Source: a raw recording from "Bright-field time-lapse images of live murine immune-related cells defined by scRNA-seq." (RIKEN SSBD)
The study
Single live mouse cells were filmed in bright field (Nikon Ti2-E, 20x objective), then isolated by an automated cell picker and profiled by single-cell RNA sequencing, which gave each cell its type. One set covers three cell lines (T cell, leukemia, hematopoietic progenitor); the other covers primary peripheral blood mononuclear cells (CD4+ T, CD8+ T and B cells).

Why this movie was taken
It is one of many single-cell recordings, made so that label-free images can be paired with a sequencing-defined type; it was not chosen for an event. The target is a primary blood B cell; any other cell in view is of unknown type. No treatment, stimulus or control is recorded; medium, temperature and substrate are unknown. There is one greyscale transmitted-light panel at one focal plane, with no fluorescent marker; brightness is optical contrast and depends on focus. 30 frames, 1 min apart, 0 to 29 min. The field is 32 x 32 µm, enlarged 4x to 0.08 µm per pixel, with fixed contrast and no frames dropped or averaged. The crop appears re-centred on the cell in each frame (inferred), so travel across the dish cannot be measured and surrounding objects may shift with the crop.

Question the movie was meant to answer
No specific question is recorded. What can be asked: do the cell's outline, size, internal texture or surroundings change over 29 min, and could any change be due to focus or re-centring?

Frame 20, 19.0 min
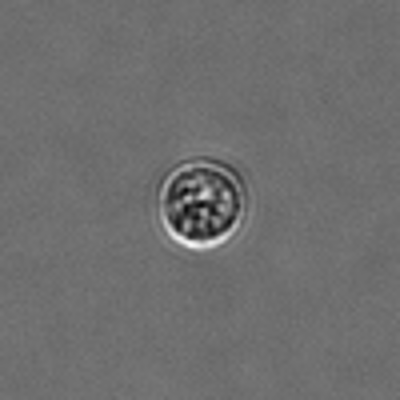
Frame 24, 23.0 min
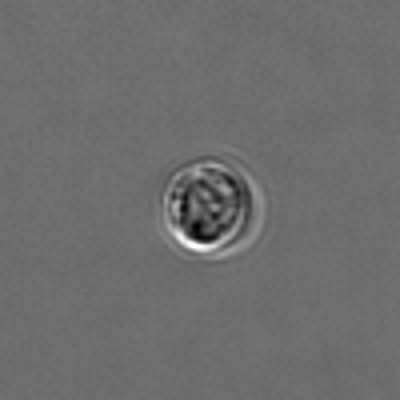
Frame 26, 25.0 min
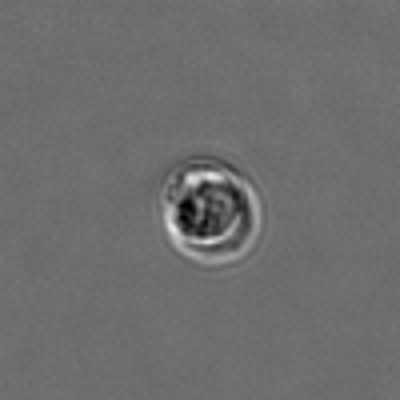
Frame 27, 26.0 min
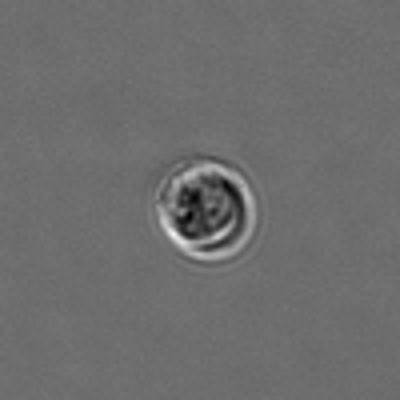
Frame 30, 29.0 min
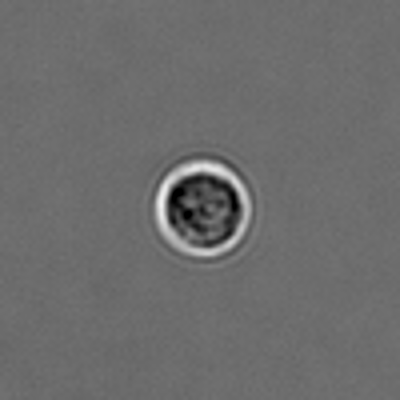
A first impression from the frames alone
The B cell seems to move into its own clear bulge: a new outline gains contrast while the old one fades. Seen: a very faint arc appears outside the cell at 21 min and is a clear crescent at 22-24 min. Its contrast rises through 26 min, and by 27-29 min it is the strong outer rim. Over the same minutes the old rim goes from complete (22 min) to an inner arc (25-26 min), a short remnant (27 min), then nothing. Dark mottled material ends up filling the formerly clear zone. This is not a bleb pulled back to its starting outline. The new boundary is kept and the old one is lost, taking about 6-7 min. Established knowledge: blebs usually expand in tens of seconds and retract in a minute or two, and cells in bleb-based migration can instead flow into the bleb while the old cortex is broken down beneath it. Inference: an unstimulated-looking blood B cell may have made one whole-cell bleb translocation. Main rival: a second, initially out-of-focus cell or ghost overlaps the target and replaces it in the re-centred crop. The exchange of contrast would look similar, but no separate second body is seen before 21 min or after 28 min.

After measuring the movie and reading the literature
Double outline is probably an image-stitching ghost
A blood B cell that seems to move into its own clear bulge is most likely one cell recorded twice, where two overlapping camera pictures taken moments apart were faded into each other.

What could not be tested comes first: the uncropped mosaics and exposure times are not available, the record does not mention tiling, and the associated paper was not found. That the pictures are stitched tiles is therefore inferred.

The first reader described the frames correctly. From 21 min a second outline strengthens beside this one B cell while the old one fades. Did the cell do this?

The strongest test ignores the cell. A bleb cannot change camera noise in empty background, whereas averaging two exposures lowers it to about 0.71 at equal weights (established). Around the cell, noise falls to 0.70 of its plateau in exactly these frames, graded from top to bottom within single frames, with the gradient reversing at the end. A linear blend between two pictures fits this better than a uniform noise change in each frame (error 0.78 against 2.05), and the noise keeps its spatial correlation, so it was not merely smoothed.

Of five other movies, one shows the process openly. In plate5_29 a pale disc appears beside the cell, two discs overlap, and the first pales and disappears. There the first disc's contrast follows the blend weight predicted from background noise (r = 0.92 over 17 frames), and the fitted ramp length, about 96 um, is the same as in the main movie, though the fit minimum is shallow. The other four of five have flat noise and no ghost in the frames viewed. So blending is found in 2 of 2 movies with double outlines and 0 of 4 without.

I conclude that the processing, not the cell, produced the exchange: the cell crossed a zone where two pictures taken moments apart were blended. A moving cell then sits at two places, and contrast passes from one copy to the other. The shifting side of the crescent and the crossing circles fit this, and a computed blend looks similar. Blending of overlaps is normal mosaic practice (PMC5504007).

Evidence that fits less well: the fitted weight reaches only 0.60 by the last frame, so the old copy should remain, but it is not visible. It would have to lie almost exactly under the new one. Simulated noise was lower than real noise, and noise correlation rose modestly in plate5_29. Two different cells in the two exposures are not excluded.

Bleb-based migration is known biology (PMC3989058), but it is not needed here. The use of this result is a warning limited to these two movies: background noise can flag false bulges and double outlines.

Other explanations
1. Whole-cell bleb translocation, about 3%. For: the outline exchange resembles it, and frame 30 shows only the new outline. Against: it cannot change noise in cell-free background; the crescent changes side within minutes; two nearly complete circles cross; plate5_29 shows the same kind of fade with largely separated discs. Not tested: membrane or actin.
2. Two different cells, with a tracker switch or one in each exposure, about 3%. For: two complete outlines. Against: no lasting second body before or after; does not by itself explain the noise. Identity of the two copies is untested.
3. Focus change alone, under 1%. Could explain the different rim of each copy, but gives no displaced second ring and no noise gradient with preserved noise correlation.
4. Whole-frame temporal averaging or video compression, under 1%. Noise correlation between successive frames is about 0, and the gradient within frames needs position-dependent weights.

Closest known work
Nearest, PMC5504007 (MIST; opened, passages): tiled time-lapse mosaics are assembled with linear or non-linear blending in overlaps; it cites 'Mosaics of scenes with moving objects'. Same: the inferred operation. Differs: the passages read do not describe a moving cell cross-fading. What is left as new is only the diagnosis for these 2 movies, not biology.
PMC3989058 (bleb migration review; opened, passages): bleb growth, cortex assembly and stabilisation. Same: the biology invoked. Differs: cannot explain background noise.
PMC11512480 (vEMstitch; not opened, abstract only): ghosting in fusion areas of stitched EM, from failed feature matching rather than moving cells.
PMC12699424 (not opened, abstract only): new cortex under the bleb membrane, old cortex degraded; resembles the first reader's idea.
PMC7028084 (not opened, abstract only): blebbing in primary T cells after partial Arp2/3 loss.

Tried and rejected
- Temporal frame blending: noise correlation between successive frames about 0.
- Smoothing or defocus as the cause of low noise: spatial noise correlation nearly unchanged in the main movie. In plate5_29 it rises modestly during the dip (lag-1 x 0.37-0.38 to 0.43-0.47), perhaps because faint real background structure is then a larger share; unexplained.
- Ring amplitude against noise weight: good in plate5_29 (old copy only; its new-copy amplitudes were unstable); in the main movie only the trend agrees, and it disagrees at frame 30 (0.11 fitted against 0.40 predicted).
- The simulated blend gave too little noise.
- The gain-3 view saturated.
- Frames 1-16 also have lower noise with an x-gradient, and cell contrast rises with noise over frames 1-22 (r = 0.73): a hint of an earlier vertical blending zone, not tested further.

